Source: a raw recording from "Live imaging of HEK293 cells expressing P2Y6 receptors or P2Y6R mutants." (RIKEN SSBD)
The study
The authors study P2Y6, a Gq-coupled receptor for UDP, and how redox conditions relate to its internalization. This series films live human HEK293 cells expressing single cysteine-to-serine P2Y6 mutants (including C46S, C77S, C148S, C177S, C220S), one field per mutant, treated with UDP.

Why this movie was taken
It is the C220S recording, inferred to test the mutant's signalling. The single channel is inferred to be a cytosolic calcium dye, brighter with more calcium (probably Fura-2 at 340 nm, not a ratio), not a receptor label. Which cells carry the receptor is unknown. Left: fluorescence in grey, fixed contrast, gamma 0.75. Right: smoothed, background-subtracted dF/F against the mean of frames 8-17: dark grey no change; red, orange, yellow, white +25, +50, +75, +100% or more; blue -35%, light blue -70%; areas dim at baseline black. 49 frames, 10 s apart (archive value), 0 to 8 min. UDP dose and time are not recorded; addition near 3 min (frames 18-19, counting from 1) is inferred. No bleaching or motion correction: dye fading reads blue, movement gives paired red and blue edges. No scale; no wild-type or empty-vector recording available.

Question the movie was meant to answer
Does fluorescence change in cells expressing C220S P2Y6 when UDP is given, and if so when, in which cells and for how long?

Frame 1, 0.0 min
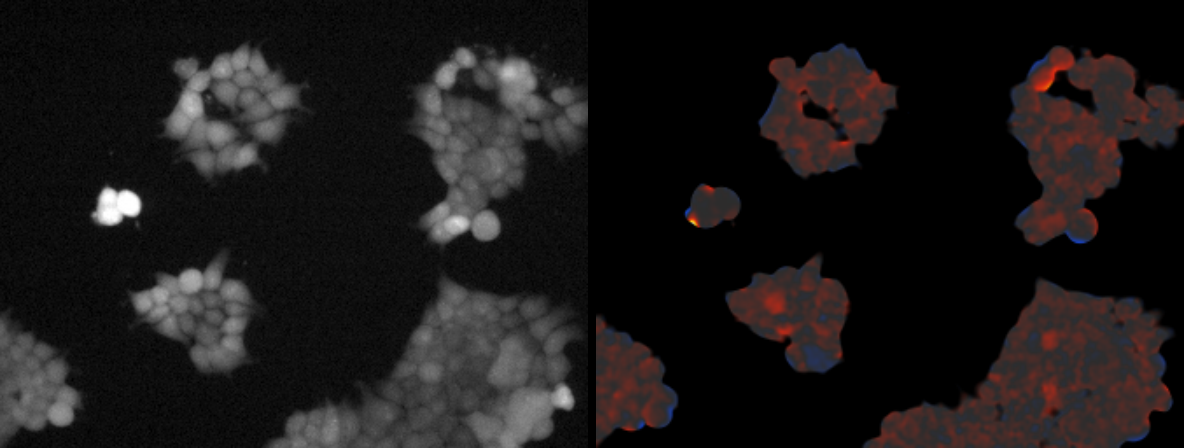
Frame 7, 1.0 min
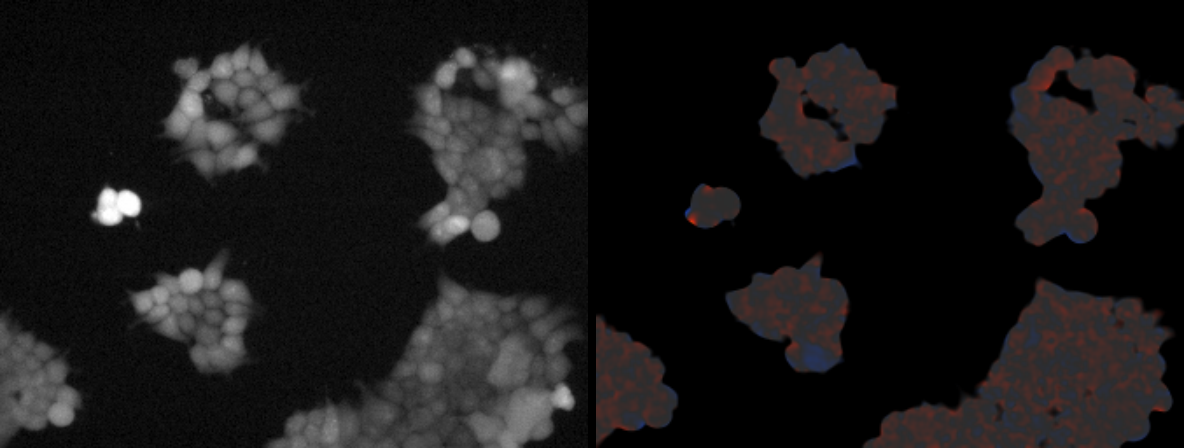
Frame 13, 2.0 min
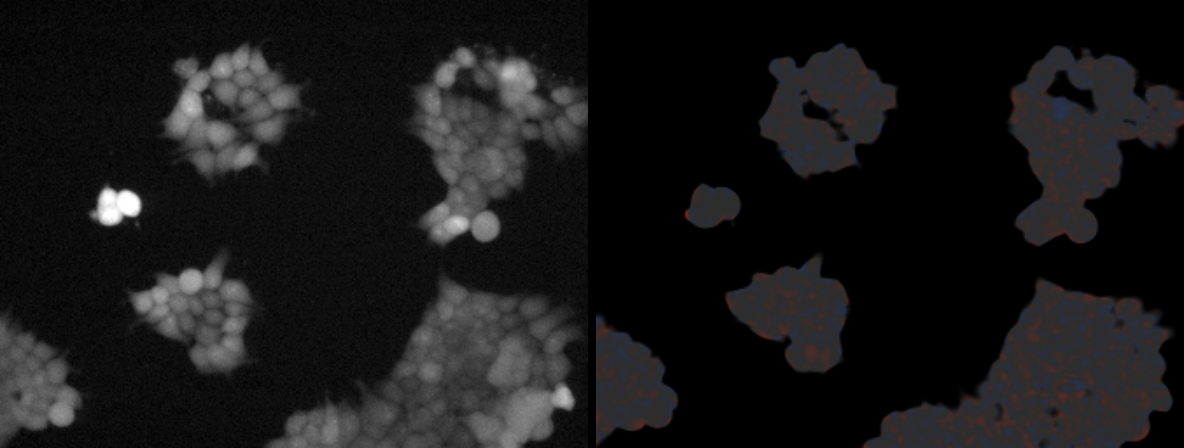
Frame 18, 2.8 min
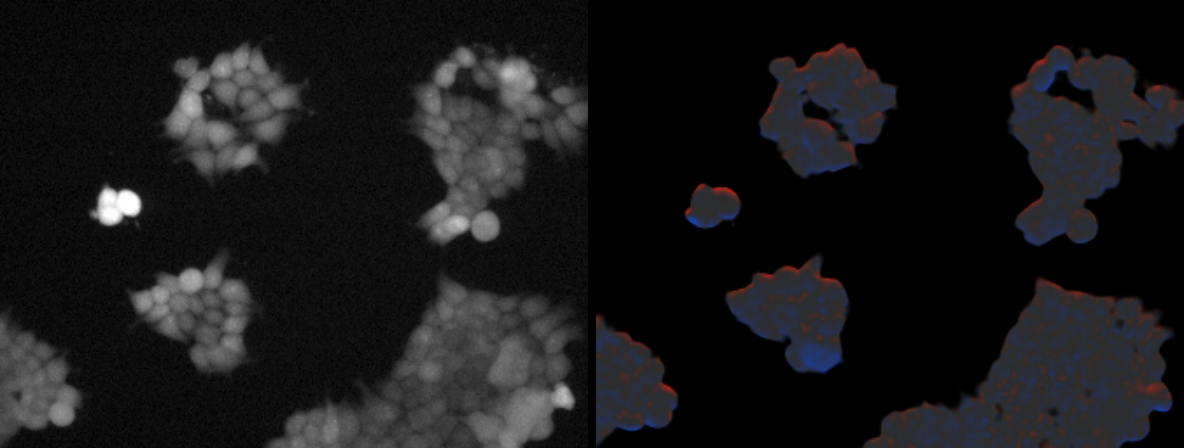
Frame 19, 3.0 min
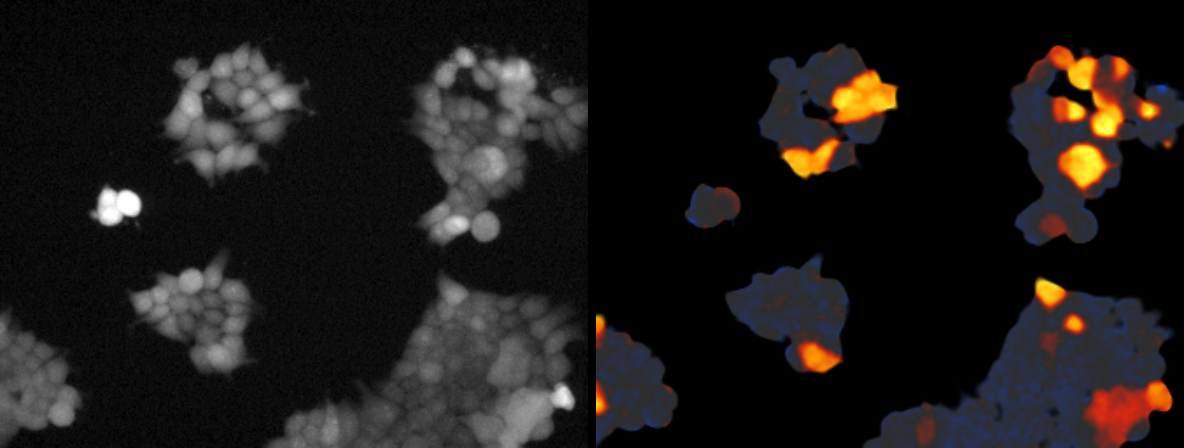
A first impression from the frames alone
Faint flickers before addition mark cells that later respond. Frames: besides the flasher, four weak patches raised before addition lie where responders appear later. They are the large-island interior cell (0.7 min; responds from 3.2 min), the foot cell (0.7-0.8 min; responds 3.0-3.3 min), the pair below the gap (1.3-1.5 min; responds 3.0 min) and the lower-lobe cell (1.5 min; weak response 3.0 min). Only about a sixth of the cell area responds, so repeated coincidence would be unlikely by chance. Inference: these cells may carry receptor that senses released nucleotide or is active without ligand, so resting flicker could act as a map of expression. Most flickers are only a few percent, matches are by eye, and a central small-island cell raised at 0.0-0.3 min never responds.

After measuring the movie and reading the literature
Cells flaring before UDP later respond to it
In four films of cells given mutant UDP receptors, all 18 cells (about 9 separate groups) that flared clearly before UDP later answered it, whereas the very faint flickers were an unreliable guide.

Two tests the idea needs cannot be run: no recording has a receptor label or vector control, and none has apyrase or antagonist. What follows is an association, measured in one field per mutant.

Before UDP is thought to arrive, a few C220S cells brighten briefly. The flasher is unmistakable: +43 to 47% at frame 11, then +59 to 66% at frame 19. The large-island interior cell and the left cell below the gap are also beyond noise; the foot cell is weak before and after; the lower-lobe cell is within its own wander. A never-responding cell starts 11-12% high and fades.

As a rule, faint flickers are unreliable. Pooled over four mutants, 136 of 434 sites of 2.5-6% lie on responders, with 162 expected, and inverted dips behave alike. Graded by cell, flicker size weakly favours responders in C220S and C46S but not in C148S or C77S. The responding area is 27% here, not a sixth, so accidental matches are easier.

Clear flares do better. Of 243 responders 18 flared by 10% or more; of 367 non-responders none. Neighbours are not independent, so I merged them: 9 of 9 groups sit on responders, chance about 0.0003, similar against nearby or brightness-matched cells. Six groups are in C46S; the other three fields give 3 of 3, chance about 0.05. At a 5% threshold two non-responders in C46S and two C177S cells also flicker. In C177S no cell responds and none of 205 flares by 10%.

Averaging or export is an unlikely cause: the association persists on pixels used without gamma removal, registration or smoothing. The 8-bit, single-wavelength export still hides any ratio.

The likely reading is that a working UDP receptor gives its host cell occasional calcium transients at rest. That is inference. Flares are a specific but insensitive sign, since 93% of responders showed none, and they do not mark the strongest responders. Generic excitability remains possible; C177S argues against it only weakly. Released nucleotide and ligand-free activity cannot be separated.

The nearest paper opened found P2Y6-dependent spontaneous oscillation in HeLa cells on silicone, absent with vector, unaffected by a P2Y6 antagonist and absent on glass. What is left as new is a HEK293, cysteine-mutant instance and a possible excess in C46S, 12 of 56 responders against 6 of 187, which needs replicate fields, wild type, tagged receptor, vector, apyrase and antagonist. The source paper could not be read.

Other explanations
1. Faint matches are chance, noise, start-of-movie drift and selection by eye: about 75% for most faint patches. For: 136 of 434 sites on responders, 162 expected, and inverted dips alike. Against: a weak graded trend in C220S and C46S (AUC 0.61 and 0.63), absent in C148S and C77S, and the interior and left gap cells, which exceed noise.

2. Excitability or dye bias: some cells release or report calcium more readily whatever the receptor. About 30%. For: no receptor label, single wavelength. Against: C177S shows neither flares nor responses (0 of 205), one field only; matching cells for brightness does not remove the association. Dye sensitivity beyond brightness is untested.

3. Ligand-free receptor activity versus nucleotide released by cells: not separable here, untested. C46S flare times spread over frames 4-11 and a few cells repeat, against one shared pulse. Neighbours often flare within 0-3 frames, but far-apart C46S cells differ by a median of only 2 frames too. A published HeLa test on silicone favours ligand-free activity.

4. Movement, debris or export: explains some site-level exceptions (a drifting speck), not whole-cell flares with <0.3 px drift; the association persists on pixels used without gamma removal, background subtraction, registration or smoothing.

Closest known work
PMC11817550 (opened; Cells 2025): HeLa cells transfected with mouse P2Y6 show spontaneous calcium oscillation without nucleotide in about 30% of cells on a silicone chamber; absent with control plasmid; lost in a G-protein-uncoupled mutant; not blocked by the P2Y6 antagonist MRS2578. Oscillating and non-oscillating cells both answer a P2Y6 agonist. Same: P2Y6-transfected cells active before agonist, Aquacosmos recording. Differs: HeLa, wild type, regular oscillation on soft substrate and NOT on glass; here HEK293, cysteine mutants, mostly single flares in 18 of 243 responders (3-21% by movie), substrate unrecorded. Left as new: only the HEK293 and cysteine-mutant instance, and a possible C46S excess.

PMC10489045 and PMC10322906 (search text only, a check, not opened): general ligand-free GPCR signalling.

PMC11045811 (search text only, a check, not opened): deleting inter-subunit disulfide bridges in the calcium-sensing receptor gives strong constitutive activity; loose analogy for C46S, different receptor class.

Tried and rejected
Faint-flicker overlap as a general rule: 136 of 434, below expectation, like inverted dips; graded by cell, two movies weakly for and two not. Matched filter for 3-frame events: z 3-6 is 19 of 35 against 12.3 expected; inverted events also enriched at z 4.5 and above, largely the dips beside flares; z>=6 is 23 of 26. Site-level exceptions to the >=10% rule, 3 of 27: C46S (153,192), a drifting speck; C77S (73,185), single-frame rise at a cell margin; C46S (25,85), jumpy; these readings are by eye. Flares marking the strongest responders: no, ranks run from 12th to 93rd percentile. One synchronous trigger: not supported. Single-field placement tests outside C46S: p 0.25, 0.07, 0.41. The C177S line in a check stopped on a script error; rerun in a check. Watershed cells are approximate; the two C77S cells flare in the same frame and may be one. Segmentation and flicker scoring used only frames 1-17, but scoring was not blind in the strict sense.

